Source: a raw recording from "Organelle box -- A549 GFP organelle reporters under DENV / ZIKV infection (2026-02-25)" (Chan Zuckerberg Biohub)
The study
Live A549 human lung adenocarcinoma cells, each well carrying one GFP-tagged organelle marker, are filmed as two uninfected replicate wells or with Dengue or Zika virus. The collection allows organelles and cells to be compared across these conditions.

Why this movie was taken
It is one uninfected control field, from well A3; the set with this marker has 17 uninfected, 9 Dengue and 8 Zika fields. Fields of one well may overlap and are not independent replicates. Left panel: GFP-tagged NCLN, a marker for endoplasmic reticulum, as the archive's maximum projection from a spinning-disk confocal, which may not span the cells' whole depth; it is reduced in size and shown with gamma 0.7 and fixed contrast, and the brightest parts can saturate. Right panel: label-free phase of the same field, reconstructed from brightfield, one plane only. Scale 0.352 µm per pixel. There are only 4 frames, at 0, 6, 12 and 18 h after the first, so cells can move, divide or detach unseen between frames. No virus was added to this well. No correction for bleaching, drift or focus was added. Nobody chose the field for what it shows; it may be uneventful.

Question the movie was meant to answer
In uninfected cells, what do the NCLN signal and the cells' shape, number and arrangement look like over 18 h, and does anything change?

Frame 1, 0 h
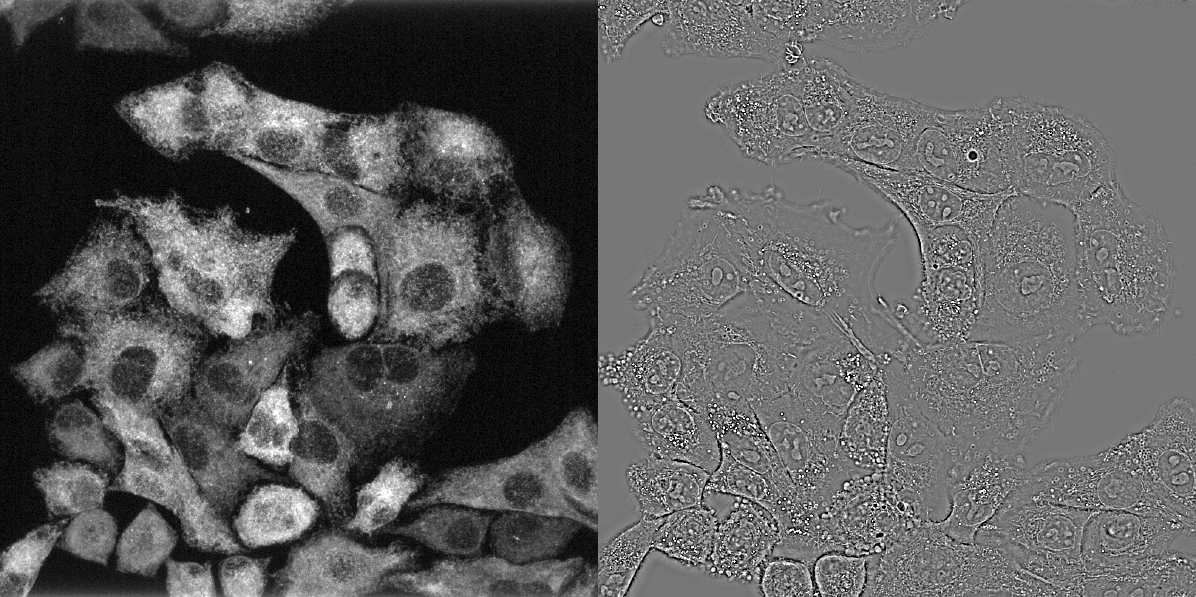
These A549 lung carcinoma cells carry GFP on nicalin (NCLN), an ER membrane protein that, in other work, partners with TMEM147 and NOMO in a ribosome-associated translocon complex that helps insert multi-spanning membrane proteins. NCLN therefore reports where ER membrane lies. The ER is one continuous membrane, from the nuclear envelope through dense perinuclear ER to peripheral tubules. Dengue and Zika viruses replicate on remodelled ER, so this uninfected well shows how much ER and cell arrangement vary without virus.

At the start the cells look attached and healthy, growing as epithelial islands with open substrate between them. NCLN fills the cytoplasm, largely spares the nuclei, outlines some with a thin rim, and frays into a fine mesh at thin edges where the ER network reaches into spread lamellae. Phase shows intact nuclei with nucleoli and many cytoplasmic granules, possibly lipid droplets or other vesicles. Brightness differs between neighbours: compact cells are often brightest, probably because thicker cytoplasm stacks more ER in the projection, though expression may also vary. Two small, bright cells pressed end to end may be recent daughters, and a broad, dim cell appears to hold two nuclei separated by an NCLN-positive line. I see no clear mitotic figure.

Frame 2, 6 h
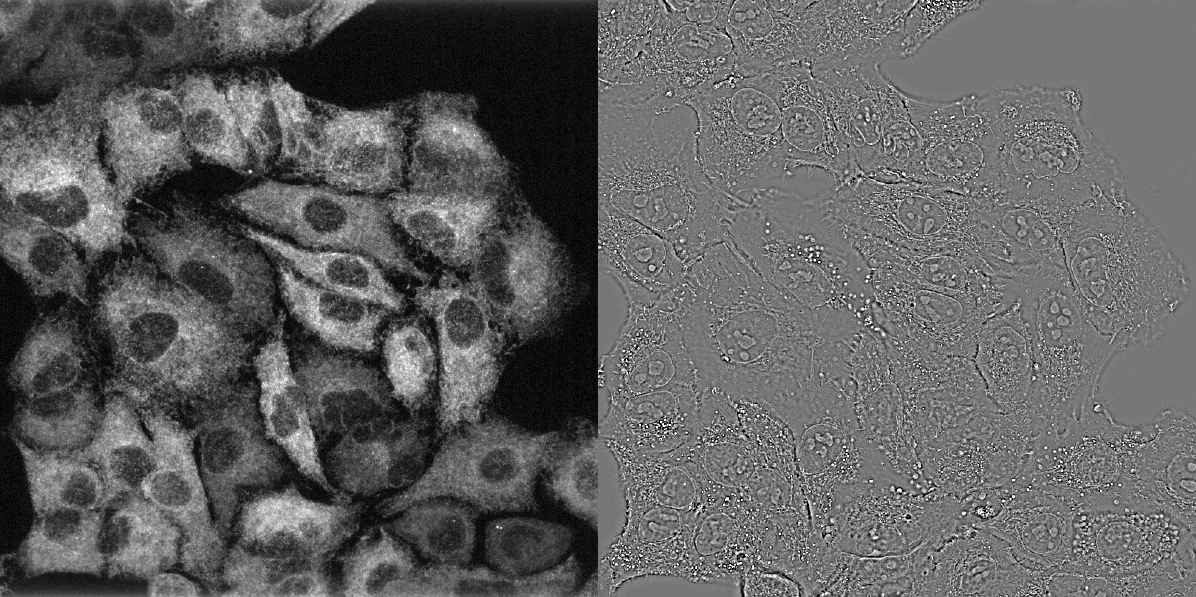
The A549 islands are spreading and merging into a more continuous sheet. NCLN-positive cells now cover about 80% of the field, up from about 65%, mostly by occupying bare substrate on the left, and the wide gap between the upper strip and lower island has shrunk to a slit. A dim pair at the lower right has barely moved, so this is not simply stage drift. Crawling and lamellar spreading probably drive it, with cells entering the field; division may contribute, but no mitosis is caught.

The ER reorganises with cell shape while remaining a fine network. NCLN thins to lacy edges in broad cells and looks denser in narrow ones. One cell now on the left has a kidney-shaped nucleus with dense NCLN in its indentation, perhaps where ER gathers near the centrosome. The dim cell with the divided nuclear area probably persists, with NCLN lines cutting into that area. A second dim cell with its own round nucleus now lies against it, so some of the small compartments along their border could belong to either cell. In the upper strip the case is clearer: two cells have lobed nuclei, with small round bodies beside the main nucleus that phase also outlines, probably lobes or micronuclei. Such irregularity occurs here without virus.

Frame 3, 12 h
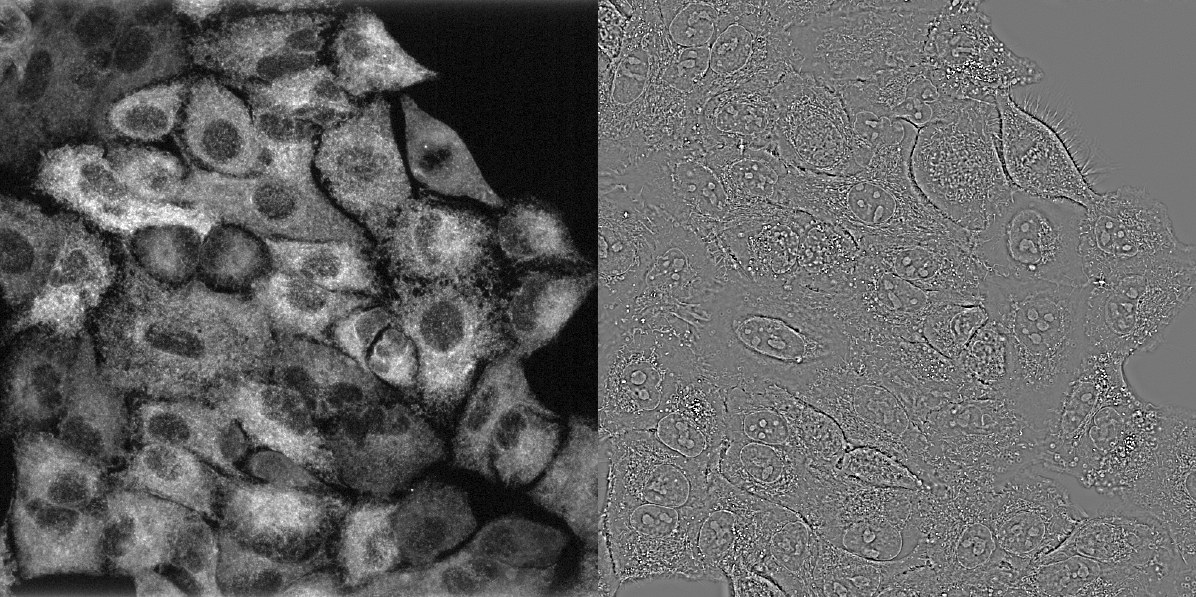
The sheet is closing, with about 86% of the field now NCLN-covered, and it shows division as well as migration. Near the free upper-right edge, a tapered cell has retracted, leaving hair-like retraction fibres in phase. It has no nuclear envelope or nucleoli. A central block about 11 by 7 µm excludes NCLN and matches a coarse bar in phase flanked by smooth zones, as expected for chromosomes on a metaphase plate between two half-spindles. In other human cells the spindle likewise sits in a zone cleared of ER (PMC9066052).

In the interior, two dim, rounded cells press together where a similarly dim, broad cell lay at 6 h. They are probably its daughters and already past mitosis: phase shows a rounded nuclear outline in each beside their contact, partly hidden by granules, where NCLN is low, while the ER is heaped on the far side of each nucleus. The division itself fell between frames. Lower in the interior, two compact, tapered cells meet at a narrow point and may be finishing cytokinesis.

Neighbouring cells have filled the slit and left-hand gaps, while the right edge stays open. In the broad cell below the pair, NCLN crosses part of an ordinary oval nucleus, so ER probably lies over it. One compact, wrinkled cell may be squeezed, engulfed or dying. Elsewhere the ER remains a fine network, and the dim cell with a compartmented nucleus probably persists.

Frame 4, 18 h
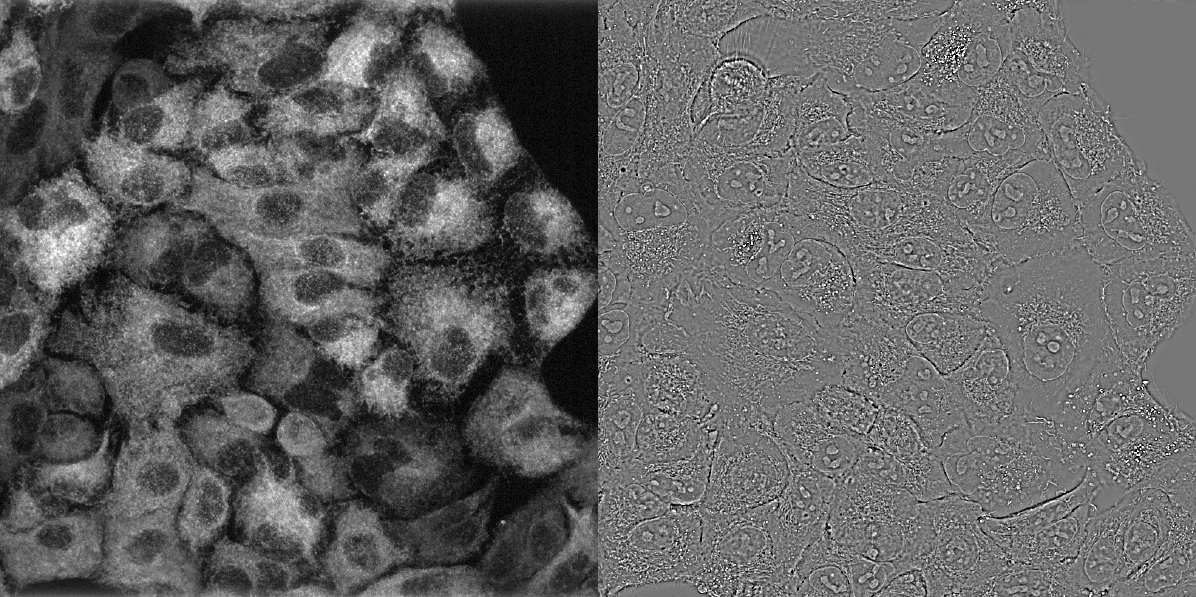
The A549 sheet is packing tighter, and another cell has probably entered mitosis. Beside a small bare strip near the upper left, a raised, round cell about 20 µm across has dim NCLN and a central NCLN-poor patch about 10 by 7 µm, with no nuclear rim. Phase shows coarse material at this patch, no nucleoli, and fine retraction fibres over the strip. This resembles the metaphase-like cell seen at 12 h, so mitosis is likelier than detachment, though no DNA label confirms it.

The paired dim cells have flattened into a broader unit. Phase now shows their two nuclei sharply, side by side with nucleoli, and ER and granules still lie on the outer side of each, which supports the reading of sister cells spreading in interphase. At the upper-right edge, the metaphase-like cell is gone and the cells there have interphase nuclei. It probably divided, but six hours is too long to say which are its daughters.

In the lower interior, two small rounded neighbours touch where the tapered pair lay, and may be the same cells, perhaps recent daughters that have not yet spread.

The earlier suspicion of a dying, wrinkled cell weakens, since compact cells with smooth nuclei now lie there. NCLN still forms fine networks that thin out in spread margins. Over 18 h, cell crowding and shape changed more clearly than ER organisation.

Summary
NCLN sits in the ER membrane, so its signal shows how A549 cells arrange their ER as they crawl, spread and divide. At 0 h the cells form islands with ER dense around the nuclei and a fine mesh in thin margins. By 6 h they have covered much of the left-hand substrate and narrowed the gap between islands, probably by migration and spreading, with cells entering the field. By 12 h the sheet is nearly continuous except along the right. One edge cell excludes NCLN from a central plate-like block and lacks a nuclear envelope, as expected near metaphase. Two dim, rounded cells in the interior are probably new daughters that already have nuclei, with ER heaped on their outer sides. By 18 h the metaphase-like cell is no longer recognisable, the pair has flattened with two sharp nuclei side by side, and a second, round cell is probably in mitosis near the upper left. The cells are more crowded, but their interphase ER remains a perinuclear mass grading into a peripheral network.

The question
The movie answers this partly. All four frames show NCLN in a cytoplasmic network that largely spares nuclei, with brightness varying between neighbours and no obvious field-wide reorganisation. Cell arrangement changes clearly: NCLN-covered area rises from about 65% to 80, 86 and 90% of the field, and recognisable nuclei rise from roughly 40 to roughly 60 (counted by eye). Separate islands merge by 6 h and become a crowded sheet by 12–18 h, when many cells look narrower. Division contributes (12 and 18 h), but six-hour gaps prevent separating it from immigration or tracking most cells. Widespread death is not evident, though detached cells could be missed. Small intensity trends cannot be judged, because of bleaching and changing cell thickness. One field cannot represent all uninfected cells.

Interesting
1. A dim cell has NCLN-positive lines dividing its nuclear area at 0 and 6 h, and probably persists to 18 h, though a second dim cell lies against it from 6 h. Two upper-strip cells at 6 h show lobed nuclei with small round bodies beside them in both panels. This could mean lobed nuclei, envelope folds or micronuclei after faulty division. Confidence is moderate for the irregularity, low for its cause. DNA and lamin labels with z-stacks and frequent imaging would test it.

2. The metaphase-like cell at 12 h is tapered, with retraction fibres, whereas the probable mitotic cell at 18 h is round. Adhesion to neighbours or the sheet edge may limit mitotic rounding, or the two may be at different stages. Confidence is high for mitosis at 12 h, moderate at 18 h and low for the explanation. Imaging DNA and cortical actin every few minutes, at edge and interior, would test it.

3. A compact cell at 12 h appears nestled against a curved neighbour, as the end-to-end pair at 0 h might also be. This could be cell-in-cell entry, overlap or simple crowding. Confidence is low, and no such structure is clear there at 18 h. Membrane labels, z-stacks and ROCK inhibition would separate entosis from overlap.

